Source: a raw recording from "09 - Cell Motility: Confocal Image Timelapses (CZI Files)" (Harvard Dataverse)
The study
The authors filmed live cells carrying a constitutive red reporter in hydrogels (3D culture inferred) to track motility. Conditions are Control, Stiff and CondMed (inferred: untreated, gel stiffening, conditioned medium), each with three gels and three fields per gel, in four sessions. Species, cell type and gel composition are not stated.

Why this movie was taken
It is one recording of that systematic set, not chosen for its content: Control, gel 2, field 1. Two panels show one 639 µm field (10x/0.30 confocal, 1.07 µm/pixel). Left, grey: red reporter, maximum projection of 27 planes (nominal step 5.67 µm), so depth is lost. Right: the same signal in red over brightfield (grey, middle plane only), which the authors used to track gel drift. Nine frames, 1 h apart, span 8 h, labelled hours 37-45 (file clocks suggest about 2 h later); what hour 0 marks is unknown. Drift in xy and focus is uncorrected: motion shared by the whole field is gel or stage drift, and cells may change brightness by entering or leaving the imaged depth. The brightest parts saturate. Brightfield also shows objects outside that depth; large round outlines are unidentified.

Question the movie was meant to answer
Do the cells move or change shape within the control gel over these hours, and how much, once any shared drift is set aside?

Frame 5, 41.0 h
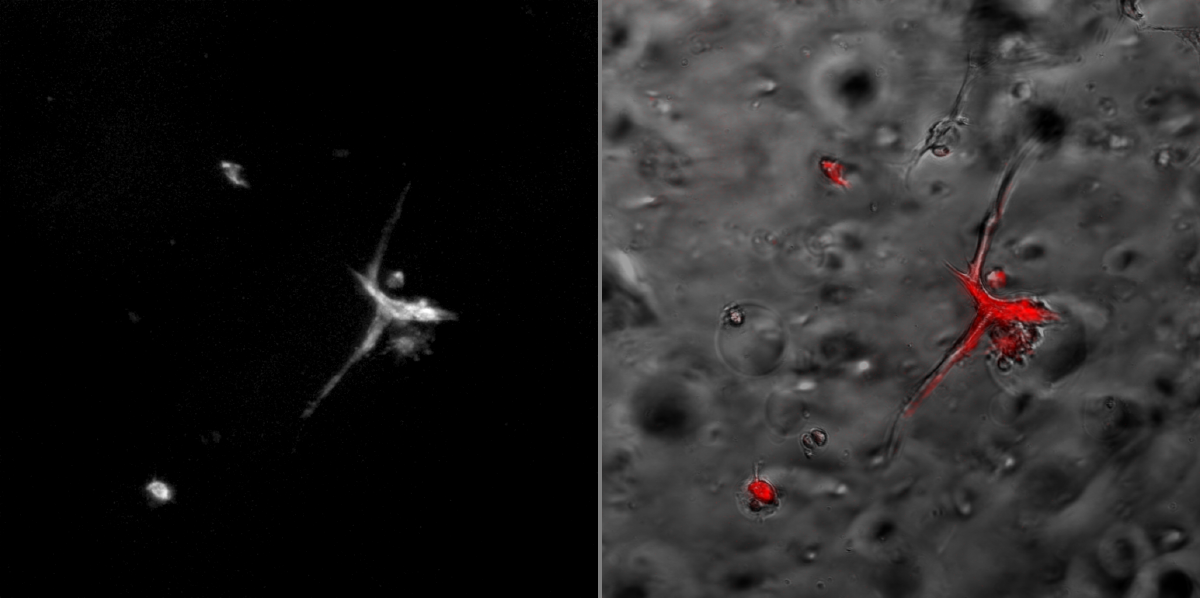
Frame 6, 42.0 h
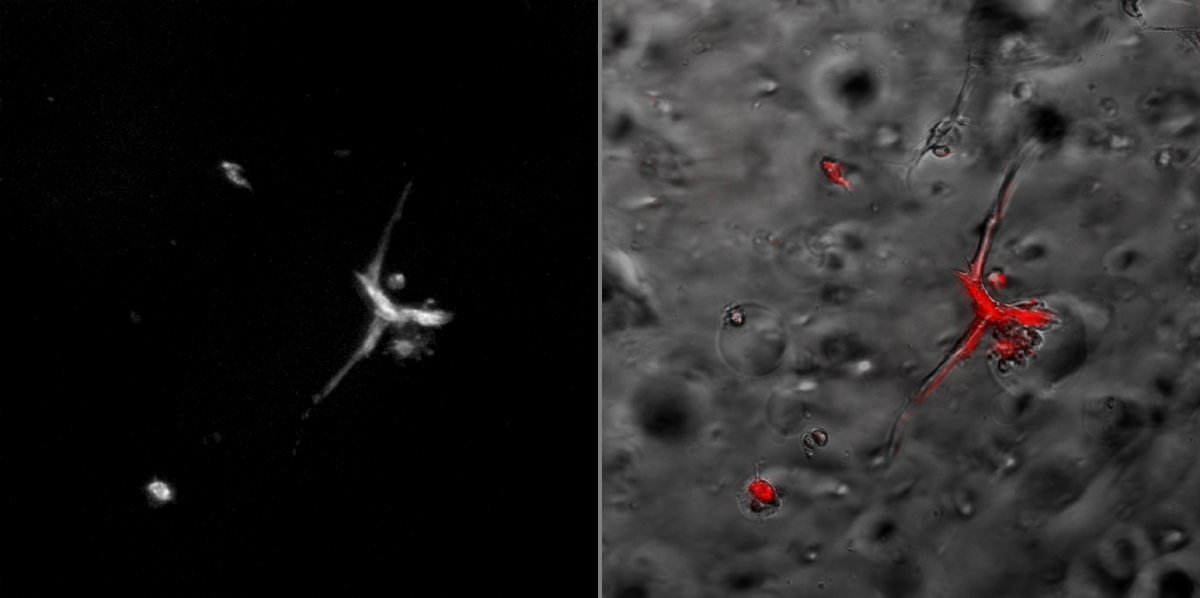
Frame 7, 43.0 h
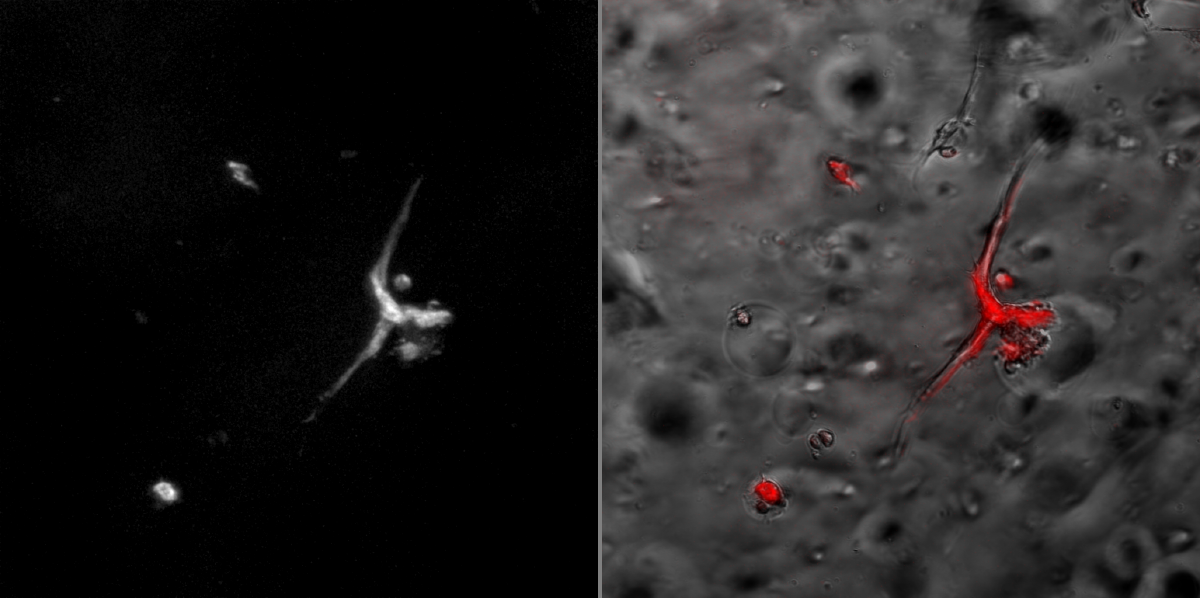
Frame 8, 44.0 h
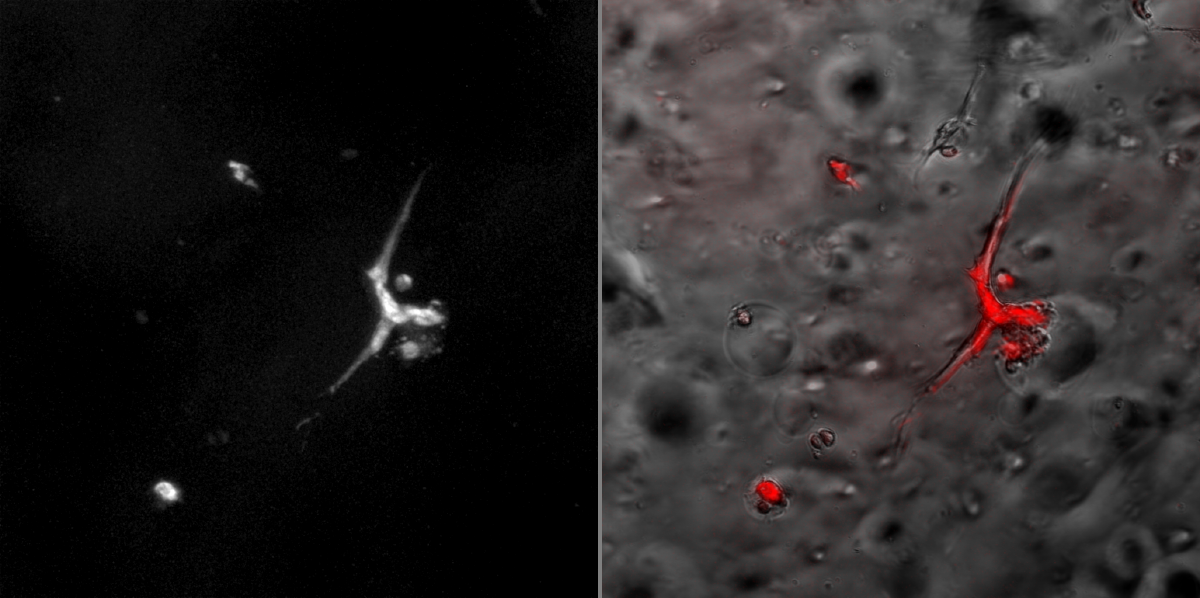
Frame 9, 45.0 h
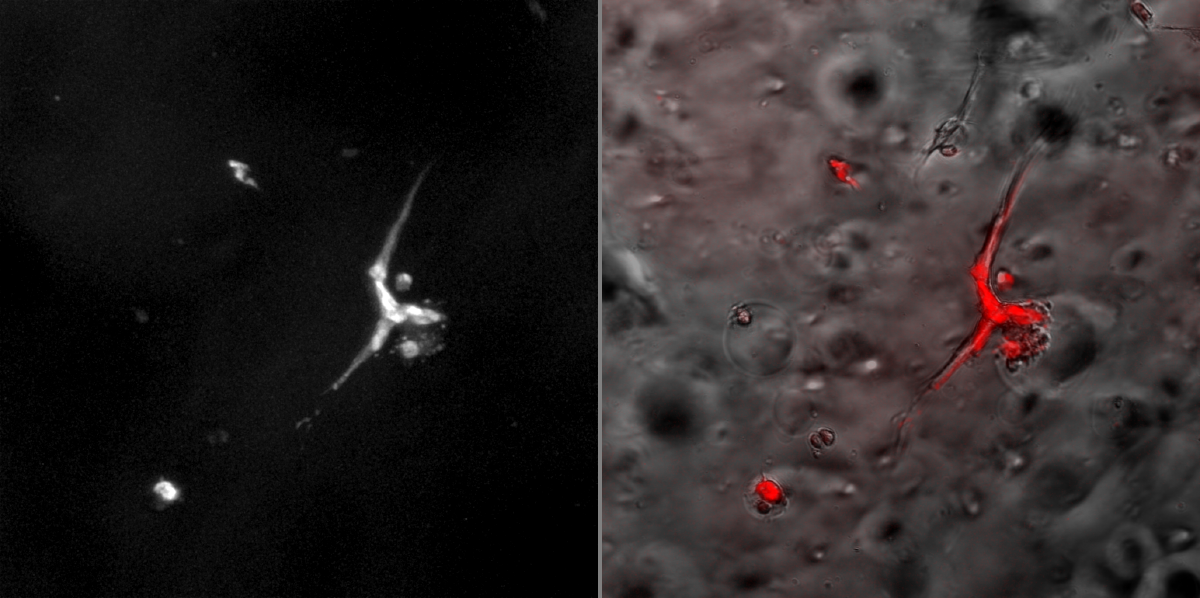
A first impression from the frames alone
A three-armed anchored cell shifts its reporter from the short arm into a pre-existing upper arm, becoming nearly bipolar without moving its body. Seen: from 42 h the short arm retreats, the branch-point spike and corner pull in, and the upper arm brightens and fills outward. Its brightfield outline does not lengthen. Drift-corrected compact cells and arm roots stay put. The earlier measurements give about half of the short-arm signal lost and more than a doubling in the upper arm relative to the lower compact cell, with the cell-plus-cluster total roughly conserved. Established: losing one adhesion in a contractile cell can redistribute tension and cytoplasm among the remaining arms. Inference: the cell may be choosing a leading direction by moving cytoplasm into an arm it already holds, rather than growing a new front. Arm tilt in the projection and saturation of the body are the main alternatives.

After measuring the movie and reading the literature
A three-armed gel cell shifts toward one arm
In one branched cell out of ten spread cells examined, two arms drew back over eight hours while a third that already existed brightened about threefold, resembling the way known branched cells pick a direction, though depth was not recorded and the cause is untested.

What cannot be tested comes first. The raw z-stack, a nuclear label and later hours are not available, so whether cytoplasm travelled from one arm to another, and whether the body follows, remains open. A projection could produce part of the brightening, and objects in other fields change up to threefold for reasons not resolved.

What is seen is one branched red cell, the only large spread one in its field. Between 41 and 45 h its short arm draws back and ends about 26 um shorter than at the start, with about half of its band signal. The spike at its branch point is pulled in. Its thin upper arm, already present, brightens 2.6-3.4 times in matched first and last frames by three references, and its red tip advances about 19 um. Its brightfield outline stays within about 1 px. Drift was removed with agreement to 1-2 px, and the two compact cells in the field barely move by the same measure.

Three corrections narrow the first reading. The lower arm also shortens, by about 47 um at the low thresholds though only about 10 um at the highest, leaving fragments; its total signal changes little with the compact-cell references because its base fills. The cell still has three arms at the end. And it is not still: its reporter centroid moves about 15 um after 41 h, which is a shift of signal, not proof of body movement.

The claim that signal is conserved is fragile. With two compact cells as reference the total is kept within about 13%, and most of the gain is at the branch point. With the round body next to the cell the total drops to 0.77 and the branch-point gain vanishes; only the upper-arm gain survives all three. A session-wide background dip in all six movies makes mid-session fading unreliable.

The best reading is ordinary repolarisation of a branched cell, about 65%; independent depth change and injury are the chief rivals. A lost adhesion or tension as cause is untested, and hourly frames cannot order loss and gain.

The exact sequence was found in 1 of 10 large spread objects in six movies, none in the five other movies; a looser withdrawal with opposite extension occurs once more. The record does not report it. Arm competition with winners and losers is already described for branched cells on networks. What remains is one example in a gel with an arm outlined beforehand.

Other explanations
1. Upper arm rising, tilting or coming into better depth, independently of the short-arm withdrawal (about 15%). For: projection only; distal upper arm is blurred in brightfield; local reference brightens 1.42x; changes up to 3x elsewhere. Against: arm landmarks within about 1 px, tip advance, compact cells at about 1.1x, gain still 2.59x by the nearest reference.
2. Injury or fragmentation of a dying cell (about 15%). For: short arm blunt and beady, lower fragments detached, granular cluster beside it. Against: the upper arm advances; loss of total is seen only with the nearest reference.
3. Illumination or black level as the whole cause (about 2%). For: session-wide dip. Against: f1 and f9 matched; opposite changes in two arms of one cell.
Remainder about 3%: other. A detail compatible with the best explanation: the upper outline may be a gel channel as much as a cell process, since outlines extend past the red at both ends; not separable here.

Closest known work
Nearest: PMC12757058 (opened, passages), branched macrophages and HUVECs on hexagonal adhesive networks; direction is decided by competition between arms, with winning and losing arms and seesaw activity at losing tips. Same: a multi-arm cell in which some arms shrink and another gains. Differs: micropatterned networks, actin-tip activity and a model; here one cell in a gel, a general reporter, hourly frames, no seesaw. What is left as new: only an example in 3D gel in which the gaining arm's outline was already present and stationary.
PMC3857815 (opened, passages): fibroblasts and HT-1080 cells in degradable PEG gels; multipolar fibroblasts, HT-1080 secondary protrusions retracted into the rear, detached fragments. Same: gel, retraction, fragments. Differs: no arm-by-arm signal budget in the passages read.
PMC6863396 (opened, passages): rear retraction in 3D matrix via membrane tension, caveolae and RhoA. Same: retraction. Differs: fast cells, mechanism tested.
PMC6391022 (not opened, search abstract only): bleb inflation by cytoplasmic redistribution without total volume change, in zebrafish germ cells; a lead only.

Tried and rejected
Conserved total as proof of transfer: withdrawn, since it holds with two references and fails with the third. 'Most signal goes to the branch point': kept only for the two compact-cell references. Masked upper-arm budget '1 to 64': replaced, because its threshold hid the dim arm; unmasked sum is 26.5 to 97.5 raw. Whole-window total: rejected for clipped background. Raw brightness in f3-f7: rejected. Start time of the lower-arm retreat before 41 h: likely in the images but uncertain, as clipping dims faint tips then; the f1/f9 difference is firm. Lower tip at higher thresholds is patchy (57-102 px at the highest); f1-f9 shortening there is only 9 px, against 44-45 px at the two lower thresholds. First-pass registration of Stiff Gel1 Image3 failed and was redone.

